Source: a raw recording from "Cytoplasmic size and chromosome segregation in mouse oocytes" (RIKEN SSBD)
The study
The authors make the cytoplasm of mouse oocytes smaller (halved) or larger (doubled), film these and control oocytes through meiosis I, and ask whether cytoplasmic volume matters for the spindle, which in oocytes has no centrosomes, and for chromosome segregation.

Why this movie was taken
It is one of many recordings made to compare oocytes of different cytoplasmic size. Whether this oocyte is halved, doubled or control was not recorded, nor was the stage at the first frame. Left panel: fluorescence, maximum projection of 11 planes 4 µm apart; green (EGFP) is probably spindle microtubules and magenta (mCherry) probably chromosomes, both inferred because the archive names no markers. Right panel: transmitted light, middle plane only. 200 frames, about 4.87 min apart, 0 to 968.7 min; 0.119 µm per pixel. The field is 53 µm, so it may not hold the whole cell. Jumps of the whole field are probably the microscope re-centring on the chromosomes. 26 frames are missing and black. Images are smoothed, gamma 0.8, with fixed contrast per channel for this movie; bleaching is uncorrected. Not chosen for its content, so it may be uneventful.

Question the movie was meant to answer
How do the green and magenta signals and the outline of the cell change over time in this oocyte, and when?

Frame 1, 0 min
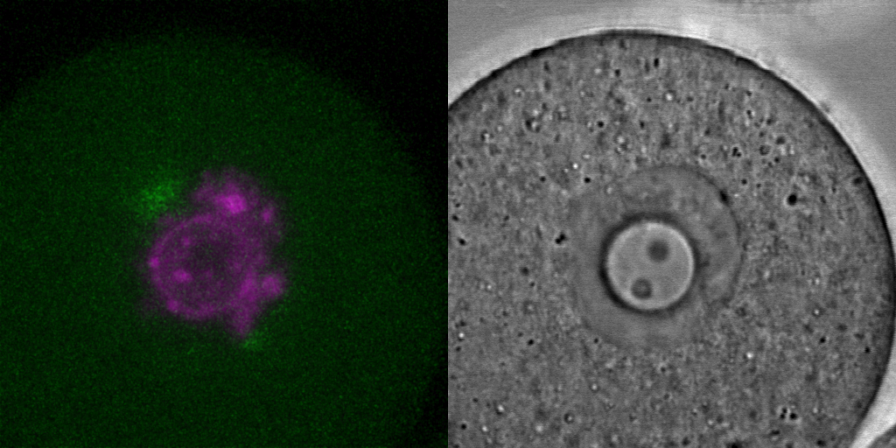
This is a fully grown mouse oocyte still in prophase I arrest, its germinal vesicle (nucleus) intact: transmitted light shows a smooth nucleus about 20 µm across in granular cytoplasm, holding one large nucleolus with two vacuole-like inclusions. The probable chromosome marker forms a rim around that nucleolus with bright clumps beside it, resembling the "surrounded nucleolus" chromatin known from oocytes competent to mature. The probable microtubule marker is diffuse through the cytoplasm, with a larger focus and a fainter one on different sides of the nucleus. These are probably microtubule-organizing centres (MTOCs), the acentriolar substitutes for centrosomes; no spindle exists yet.

In other work, Cdk1 activation breaks down the nuclear envelope, chromosomes condense, and MTOCs fragment and spread while microtubules grow around the chromosomes. This mass becomes a bipolar spindle, which actin moves to the cortex; the spindle checkpoint delays anaphase until kinetochores attach, then homologues separate and a small polar body is extruded.

The experiment asks whether cytoplasmic volume alters this, perhaps by changing the supply of spindle components or diluting the checkpoint signal made at kinetochores. This oocyte's size class is unknown and part of it lies outside the field, so the movie alone cannot answer that; it can time the steps in one cell.

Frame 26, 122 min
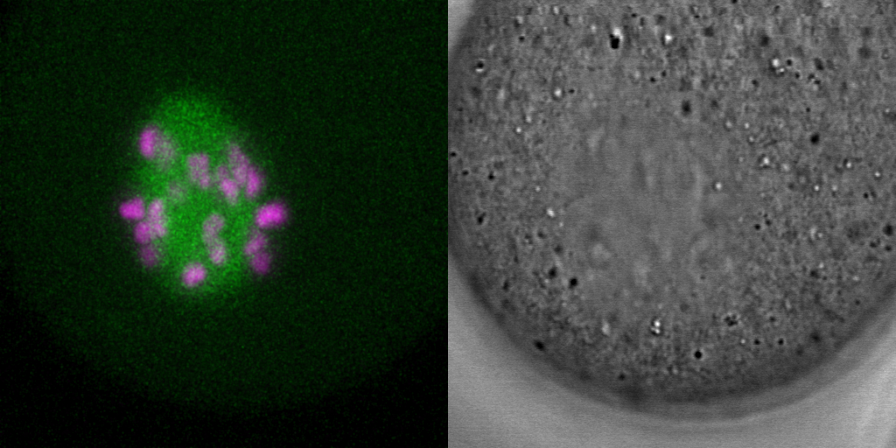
The oocyte has resumed meiosis and is building a spindle around its chromosomes. The nuclear envelope breaks down between 29 and 34 min: the germinal vesicle and nucleolus are intact at 29 min, although the chromatin is already drawing into threads, and both are gone at 34 min. A curved line at 39 min may be an envelope remnant. Chromatin collapses into one dense, brighter mass in the same interval, consistent with Cdk1-driven condensation. The presumed MTOC foci beside the nucleus fade over the same period, which fits their dispersal (in other mouse oocytes MTOCs are decondensed and stretched into fragments [PMC4501430]), though small ones could be missed.

Microtubule growth follows about 15 to 20 min later. None is evident at 44 min; at 49 min weak patches appear against the chromatin, and by 63 min the chromosomes are wrapped in signal nearly as bright as it is at 122 min, so nucleation is rapid and the rest is mostly growth in size. From 78 min the clump opens and the mass lengthens near the cell's centre. By 122 min it is an ovoid about 25 µm long, excluding cytoplasmic granules. Separate chromosomes, probably bivalents, now lie spread over it, many at its edge, suggesting that growing microtubules push them outward. This is prometaphase: no metaphase plate has formed, and bipolarity is not yet clear.

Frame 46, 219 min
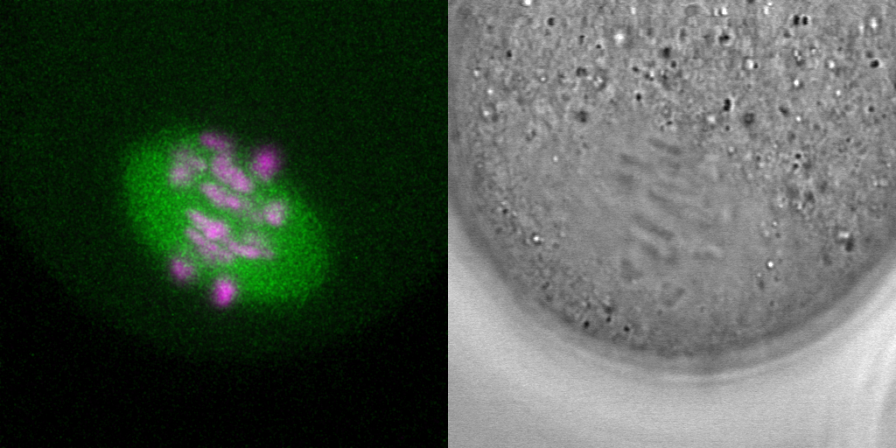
The oocyte has organised its microtubule mass into a recognisably bipolar spindle and gathered its chromosomes across the middle. At 136 min several chromosomes already lie parallel to the long axis. They collect into a broad equatorial band by 156 to 170 min, tightest near 175 min, leaving chromosome-free microtubules on both sides. Sorting of microtubules by motors probably separates the poles, while chromosome arms and kinetochores are moved toward the equator.

By 204 to 219 min the spindle is nearly 30 µm long with broad poles, and rod-like chromosomes run along its axis, also visible in transmitted light. They are probably bivalents pulled toward opposite poles by their homologous kinetochores. Attachment itself is not visible, and the band has loosened again by 219 min: rods are staggered and compact chromosomes sit at its rim, so this is late prometaphase or early metaphase.

The axis also turns, and the spindle's centre moves from about 23 to 16 µm from the cortex. Elongation cannot shift the centre, so this fits the start of migration, probably actin-driven, although rotation of the whole cell could contribute in projection. No anaphase has occurred.

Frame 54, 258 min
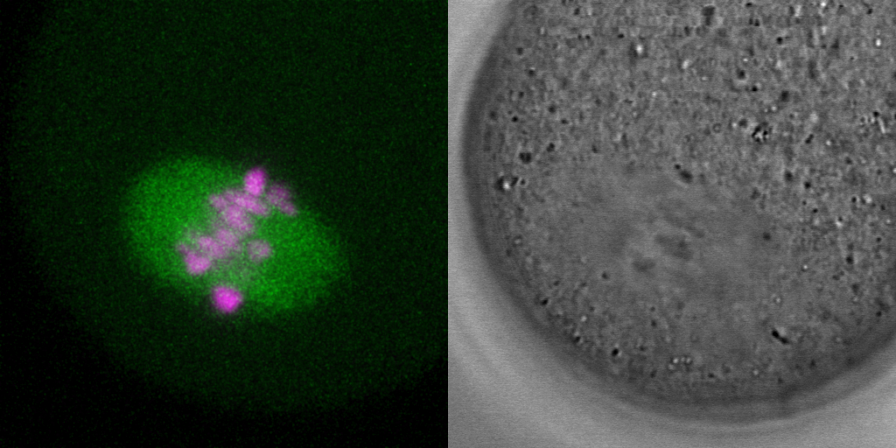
The oocyte is congressing its chromosomes into a tighter metaphase I plate. Its rods are still staggered along the bipolar spindle at 219 to 234 min, gather by 239 to 243 min, and form an oblique band across the middle by 253 to 258 min. Opposing pulls on homologous kinetochores, with motors acting on chromosome arms, probably produce this balance at the equator. Alignment remains incomplete at 258 min: a compact chromosome or cluster sits at the spindle's edge and another lies off the plate toward one pole. If any are still wrongly attached, the spindle checkpoint could delay anaphase, but neither can be seen here.

The spindle stays near 28 to 30 µm long while its axis turns, so alignment needs no further elongation. The gap between its nearer end and the cortex widens rather than closing, which weakens the case for sustained migration, although cell rotation or tilt could contribute. Homologues have not separated.

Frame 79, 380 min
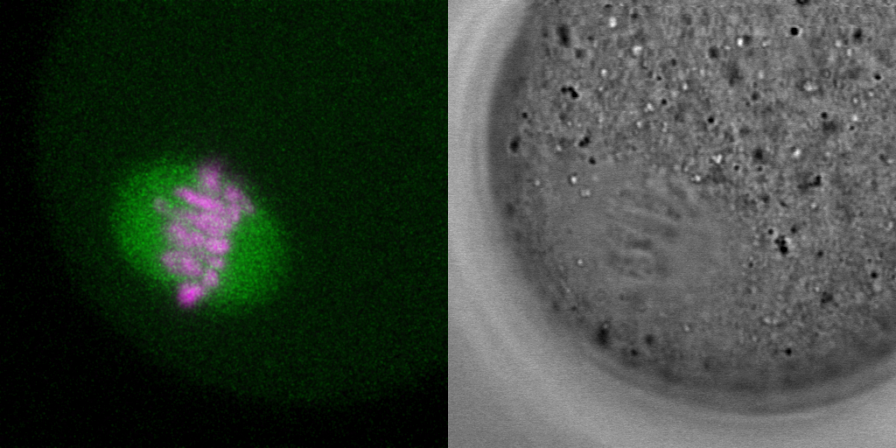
The oocyte holds in late prometaphase or early metaphase, still correcting chromosome positions two hours after its plate first tightened. The bivalents form a fairly compact band at 277 min with one rod trailing toward a pole, look scattered at 297 min, and regroup by 312 to 321 min. A lone chromosome lies well off the plate at 341 min and another lags at the spindle edge at 360 min. By 380 min rods lie side by side along the spindle axis in a broad plate, so the tightening at 258 min was not lasting. Some loosening may be spindle tilt, but the isolated chromosomes suggest real excursions, probably as kinetochore attachments break and re-form.

The spindle shortens in projection from about 28 to 24 µm, by tilt or true contraction. Its centre moves from about 19 to 14 µm from the cortex by 302 min and then stays within 14 to 16 µm, so the approach that paused at 258 min has resumed and now holds. Actin-driven migration is the likely cause, with whole-cell rotation as an alternative. Homologues remain together and the visible cortex stays smooth, consistent with continued checkpoint restraint, though checkpoint activity is not reported here.

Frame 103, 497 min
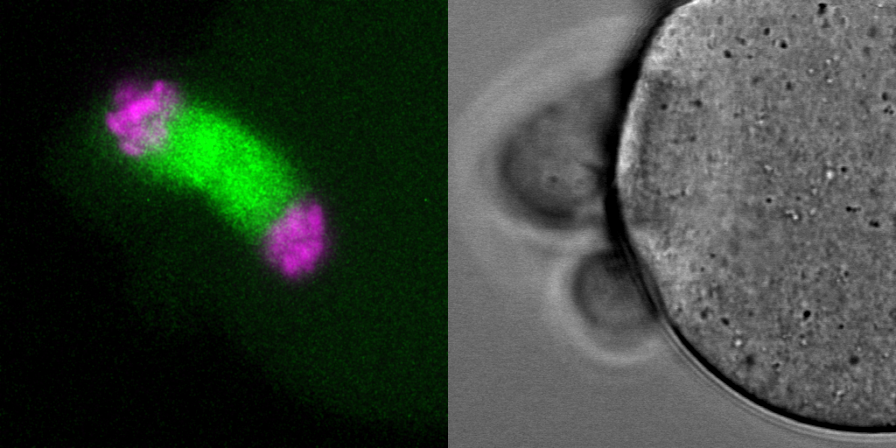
The oocyte has completed homologue separation and is extruding its polar body. Until 477 min the bivalents still sit around the spindle's middle; their spread at 458 min probably reflects tilt. The spindle again reaches about 27 to 28 µm near 414 to 433 min, favouring tilt over contraction for its earlier shortening. Its centre comes from about 15 to 10 µm from the cortex and its nearer end to within about 2 µm, so the approach continues in steps, whether by actin-driven migration or cell rotation.

Anaphase begins between 477 and 482 min, about 7.5 h after envelope breakdown. Checkpoint release and separase cutting of arm cohesin probably triggered it. The two sets are already about 13 µm apart at 482 min, 21 µm at 487 min and 23 to 25 µm by 492 to 497 min, with no laggard visible. The cortex is still smooth at 482 min and protrudes by 487 min, so protrusion follows anaphase onset, as in other mouse oocytes, where falling Cdk1 activity drives the spindle into the cortex [PMC6168559]. Microtubules, sparse between the sets at 482 min, then concentrate there as a curved central spindle. By 492 min a thin dark line crosses its middle, probably the antiparallel overlap. The outer set lies beyond the main cell outline, near the larger of two protrusions, presumably the forming polar body; the smaller may be a bleb. Completed cytokinesis is not evident.

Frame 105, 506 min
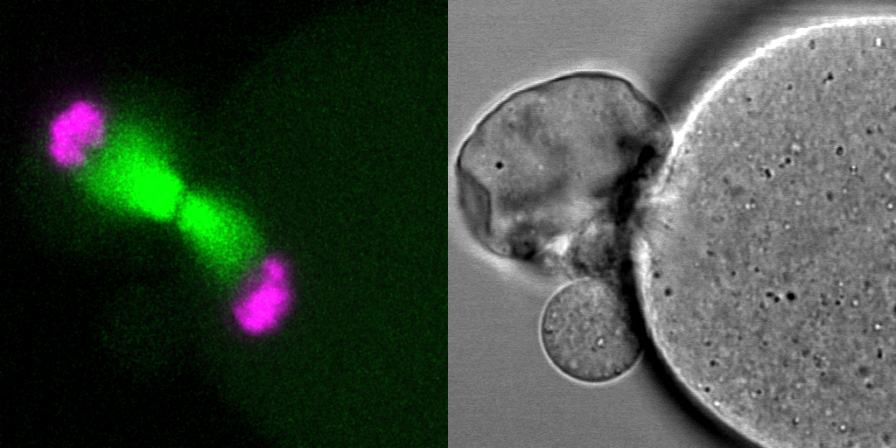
The oocyte is now pinching off its first polar body, its cleavage furrow squeezing the central spindle into a midbody-like bridge. Within about 10 min the microtubules change from a curved barrel about 10 µm wide into two halves that narrow to a waist of about 6 µm where the larger protrusion meets the oocyte. An actomyosin ring probably bundles them there, although no ring is labelled. The thin dark line that crossed the full-width barrel at 492 min now divides the halves as a gap at the waist. Because it was there before the furrow narrowed the spindle, it probably marks the antiparallel overlap, where dense proteins can exclude microtubule markers, rather than a severed bridge.

The homologue sets move from about 23 to 30 µm apart, probably as midzone microtubules slide and the furrow ingresses. Both sets become more compact, and no laggard or chromatin bridge is visible. The outer set lies inside the larger protrusion, supporting its identity as the polar body; the smaller sphere contains no detectable chromosomes, fitting a bleb. Refocusing exaggerates the protrusions' apparent growth. Abscission, the final cut, is not shown.

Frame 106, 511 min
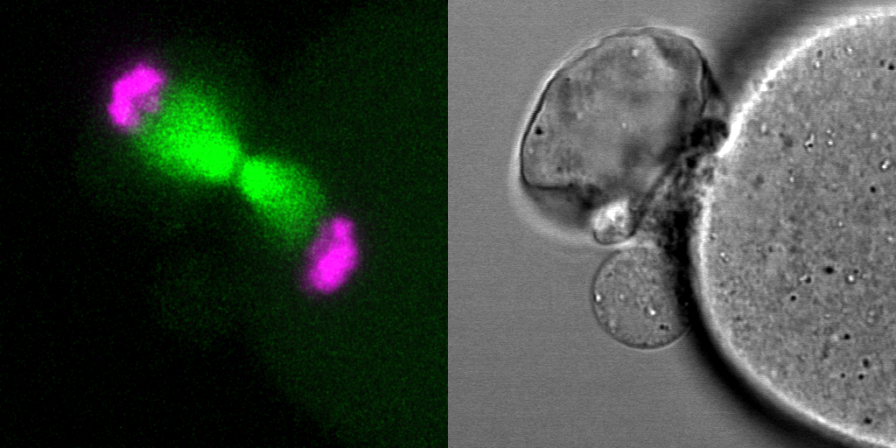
The oocyte has largely finished separating its chromosome sets and now holds them either side of the midbody-like bridge. The homologue sets stay about 30 µm apart and roughly 15 µm either side of the gap, so the rapid separation seen up to 506 min has nearly stopped; their common displacement is field re-centring.

The microtubules barely change in amount or distribution over these 5 min. The polar-body half keeps nearly twice the signal of the half inside the oocyte, and in both halves most of it lies near the gap, with thinner signal toward the chromosomes. This suggests stable bundles beside the overlap, although the brightest parts exceed the display range and could hide change. The dark gap persists and looks somewhat more distinct, supporting a dense midbody zone, but severing cannot be excluded at this resolution.

The outer set now looks like a curved plate, concave toward the microtubules, and the inner set remains a compact bar. Neither shows a laggard or visible nuclear envelope. The larger protrusion still abuts the oocyte at the gap, so abscission is not demonstrated.

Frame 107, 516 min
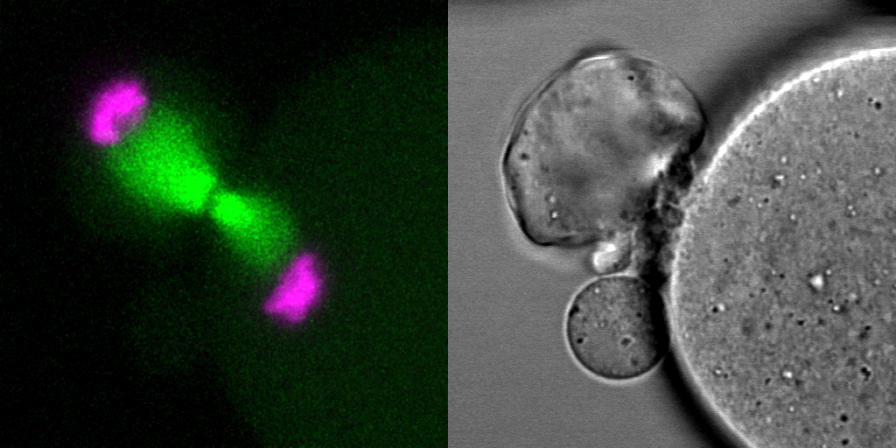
The oocyte is in late telophase I, holding its homologue sets apart while the bridge to the polar body starts to lose microtubules on the oocyte's side. The sets are still about 30 µm apart, each about 15 µm from the dark gap, so the end of rapid spindle elongation now holds over two intervals. The whole axis turns by only about 6°, probably from movement of the cell or polar body.

The microtubule signal inside the oocyte falls by roughly a sixth in 5 min, both beside the gap and nearer the chromosomes, while the polar-body half does not change. Disassembly may therefore be starting on the oocyte's side. Bleaching would dim both halves, but focus or tilt could contribute, and one interval is a weak trend.

The outer chromosomes form a curved, partly hollow plate and the inner set a compact wedge; neither is visibly decondensing, and tilt could explain their shapes. The gap remains in the cleft between oocyte and polar body, fitting a persistent midbody, and abscission is still not shown.

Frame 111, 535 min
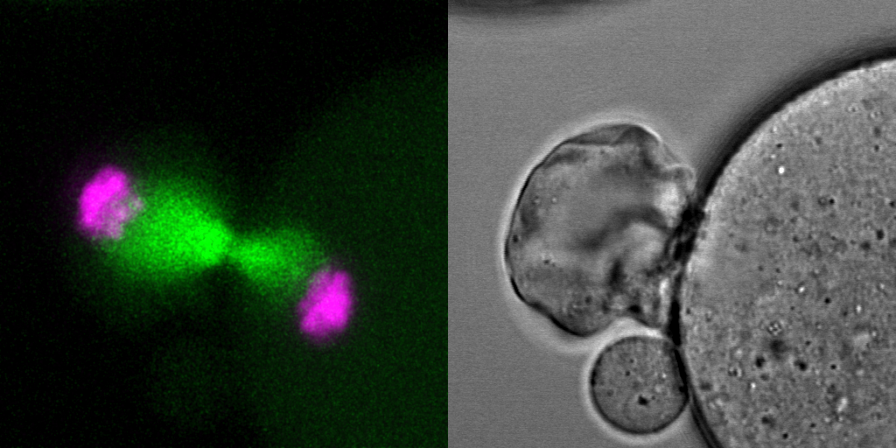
The oocyte is still in telophase I, and microtubules on its own side of the bridge are now thinning. Through 526 min a dense microtubule focus flanks the dark gap there, but by 535 min it has dimmed and tapers to a thin stalk, with about a fifth of that half's signal lost in 10 min. The polar-body half stays broad, densest near the bridge, and loses none, so it now holds nearly three times as much. This asymmetry probably reflects faster disassembly in the oocyte, and is too one-sided for bleaching alone, although tilt or focus could add to it.

The waist narrows, and the dark gap survives there only as a narrow dip. Neither this nor the dimming demonstrates abscission.

The homologue sets remain about 28 to 30 µm apart while their axis turns roughly 20°, as the polar body shifts along the oocyte surface toward the smaller sphere. A dimmer patch overlapping microtubule signal appears on the inner face of the outer chromosomes; a tilted plate is likelier than decondensation, because the oocyte's set stays compact.

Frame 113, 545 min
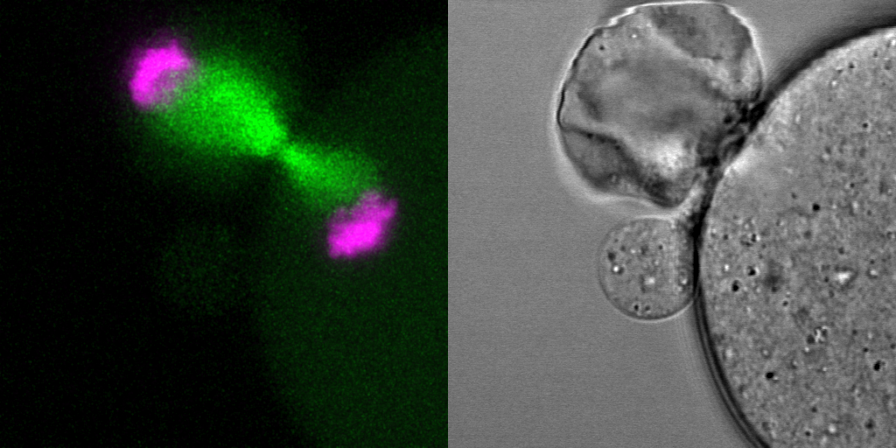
The oocyte stays in telophase I, still joined to its polar body by a narrow microtubule bridge. The homologue sets remain about 30 µm apart. The oocyte's half keeps about the same total microtubule signal as at 535 min, so the loss there has paused, but less of it lies beside the waist and more lies near the chromosomes. Disassembly at the bridge with regrowth around the chromosomes would explain this, as would a change of tilt. The polar-body half is still broader and densest near the bridge, so that asymmetry persists. The dark gap remains as a narrow dip where the two halves almost meet, which favours an intact bundled midbody but cannot exclude a cut below this resolution.

The bridge axis turns another 12° or so, now in the opposite direction, while the polar body and smaller sphere turn the same way and keep their spacing. Rotation of the whole cell now explains this better than the polar body sliding along its surface.

The outer chromosomes form a bright crescent with a dim inner face, still fitting a tilted, cupped plate. Neither set visibly decondenses.

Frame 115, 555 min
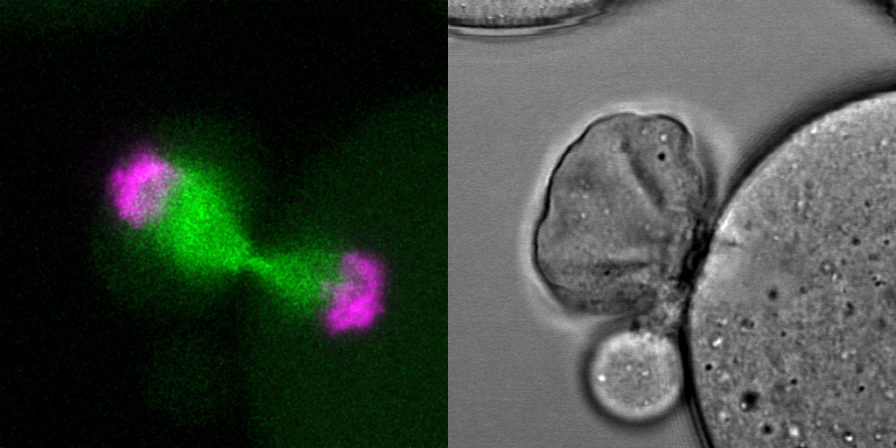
The oocyte remains in telophase I, and its bridge to the polar body is now thinner and acts like a hinge. The oocyte-side microtubules and their chromosomes swing together by roughly 25 to 30° about the waist, while the polar-body half barely turns, so the axis is now bent. The common turn of polar body and smaller sphere, about 10°, cannot account for this alone. The inner half-spindle probably pivots in the cytoplasm or tilts in depth, which would also explain the homologue sets drawing closer in projection, from about 30 to 28 µm.

The dense microtubule patches beside the waist fade on both sides, leaving a slender, continuous thread. Unbundling or disassembly is likely, since cytoplasmic signal hardly changes, though tilt could contribute. The thread argues against complete severing; the earlier dip has not persisted.

The inner set now also looks like a hollowed plate, weakening its earlier use as a compact reference. Tilt probably reveals this shape; neither set clearly decondenses. The protrusions' smaller outlines probably reflect refocusing.

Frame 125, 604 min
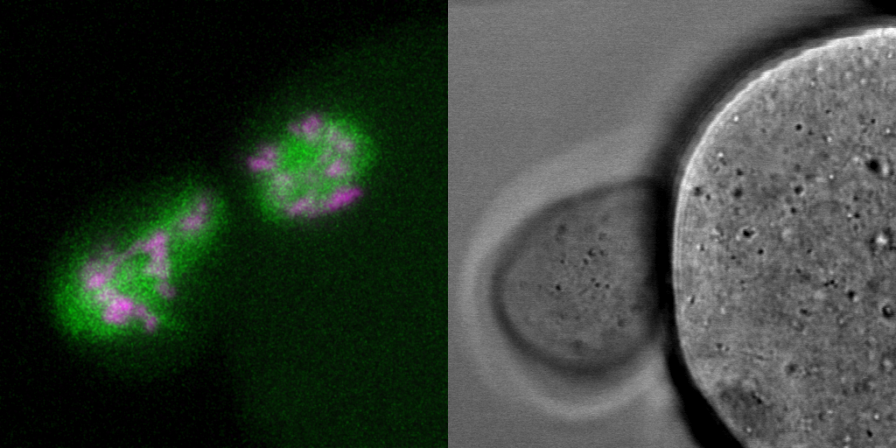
The oocyte has left meiosis I and is building a meiosis II spindle, with no visible nucleus in between. Between 555 and 570 min the microtubule thread disappears and the remains of the spindle become diffuse, while the oocyte's compact chromosome plate loosens into separate bodies. The thread's loss fits midbody disassembly, but does not prove abscission.

Regrowth is quick. By 579 min an elongated microtubule mass carries the oocyte's chromosomes, mostly along its edges, and by 589 min it is denser and about 20 µm long. Rebounding Cdk1 activity, with Mos–MAPK keeping the chromosomes condensed, probably drives this. By 604 min the mass looks rounder, about 14 µm across, and chromosomes ring its centre near the cortex facing the polar body. Spindle tilt could explain this shape; no metaphase plate is evident.

The polar body, wrinkled at 555 min and smoothly rounded by 570 min, also assembles microtubules around its chromosomes. Its chromosomes disperse later, over an irregular mass stretched toward the oocyte by 604 min, suggesting that it inherited similar assembly activity.

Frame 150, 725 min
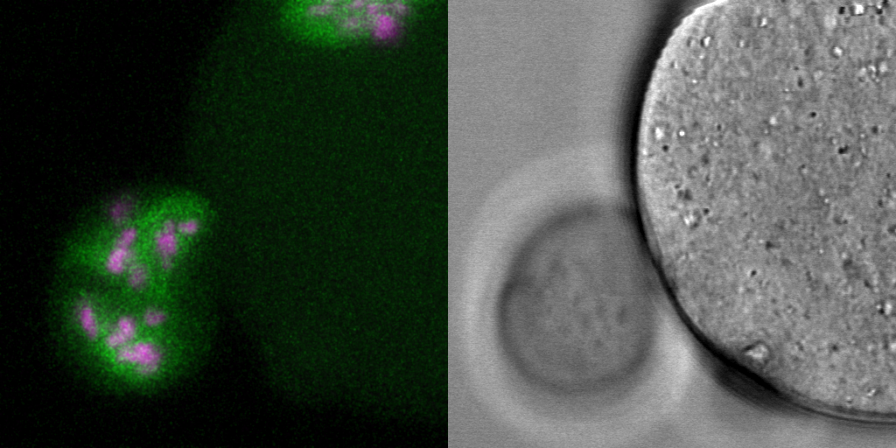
The oocyte has built a bipolar meiosis II spindle and assembled a metaphase plate. From 613 to 633 min its chromosomes are spread singly across a round microtubule mass. By 638 min the mass is an ovoid about 20 µm long, with a band of chromosomes across its middle, probably balanced by pulls on sister kinetochores. The band persists through 696 min. At 701 to 706 min it opens into a disc of separate bodies while microtubules still project beyond one side, fitting a plate tilted toward the viewer better than lost alignment. The round view before 638 min may likewise be a forming plate seen end-on. A bright chromosome or cluster stays at its rim. No anaphase is visible, consistent with the Emi2-maintained metaphase II arrest known in mouse oocytes, although by 725 min the spindle is cut off by the field.

The polar body's chromosomes stay scattered in irregular microtubules with no plate, so its assembly does not become similarly ordered. The two chromosome sets part quickly, from roughly 22 to 35 µm between 604 and 618 min, and lie about 45 µm apart by 706 min. This suggests that the bridge no longer tethers them; abscission itself remains unseen.

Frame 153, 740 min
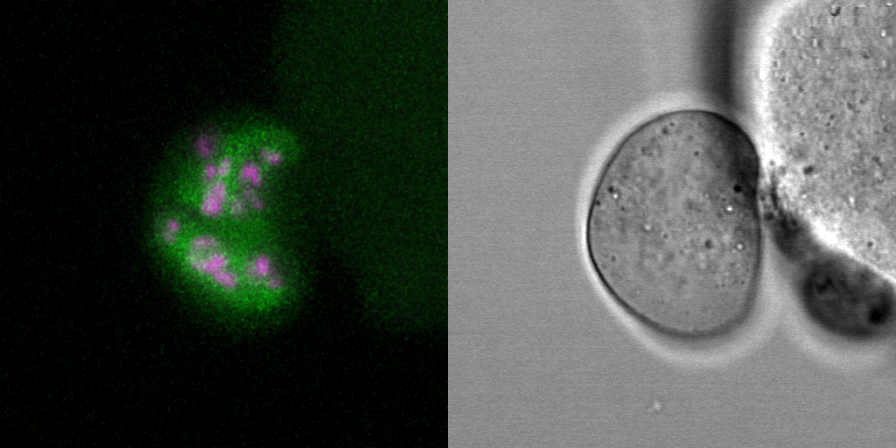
The polar body stays in a disordered, M-phase-like state, its condensed chromosomes still held in two loose groups within a bent microtubule mass. Over 15 min a few chromosomes change their spacing by a few micrometres, probably through motors or changing attachments. The groups, roughly 10 to 12 µm apart, neither form a plate nor separate as in anaphase. The polar body may lack the balanced bipolar forces needed for alignment, although tilt could hide some order.

Its cytoplasm, now in focus, shows small vesicles but no nucleus, supporting continued M-phase rather than return to interphase. A smooth outline argues against fragmentation; its apparent growth reflects refocusing. The polar body's flattened side presses against the oocyte, but contact says nothing about abscission.

The oocyte's meiosis II spindle leaves the field by 735 min as the microscope shifts toward the polar body, so its metaphase arrest can no longer be tested here.

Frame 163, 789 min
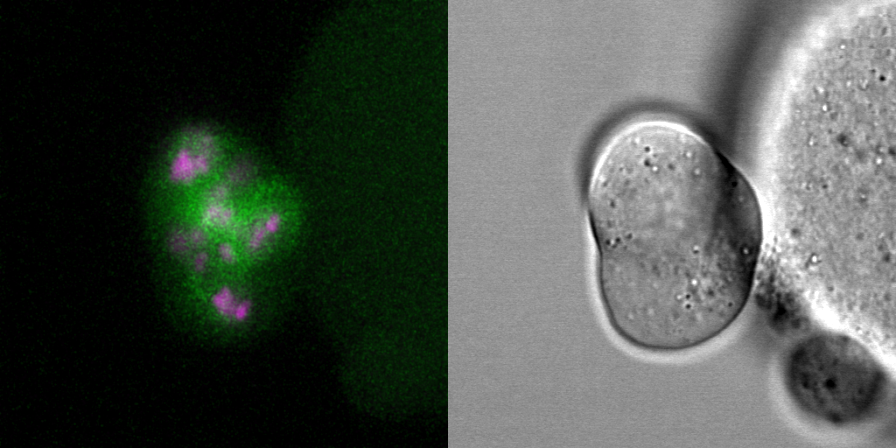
The polar body's cortex has begun to contract unevenly, reshaping it without dividing it. It is smooth and rounded through 755 min, and one free flank flattens at 759 min. By 769 min it has a bulging lobe bounded by a shallow furrow on that side, and by 789 min this furrow has changed position without clearly deepening. Local actomyosin contraction is probably responsible, perhaps as an abortive cytokinesis or early fragmentation, so the smooth outline at 740 min was no lasting sign of stability.

Its chromosomes regroup with the shape change: the two loose groups give way to a cluster in the new lobe, one at the opposite end and others scattered between. Their overall spread widens from about 17 µm at 750 min to 21 µm, but no central spindle appears, so this looks unlike ordered anaphase. The microtubules are rearranged rather than lost: the bent mass becomes a dense central patch with an arm toward the oocyte and thinner signal at the periphery, while the total stays about the same. Motors gathering microtubules, or the cell's change of shape, could do this. Falling Cdk1 activity could explain the contractility, but persistent microtubules and compact chromosomes without a nucleus give it no support.

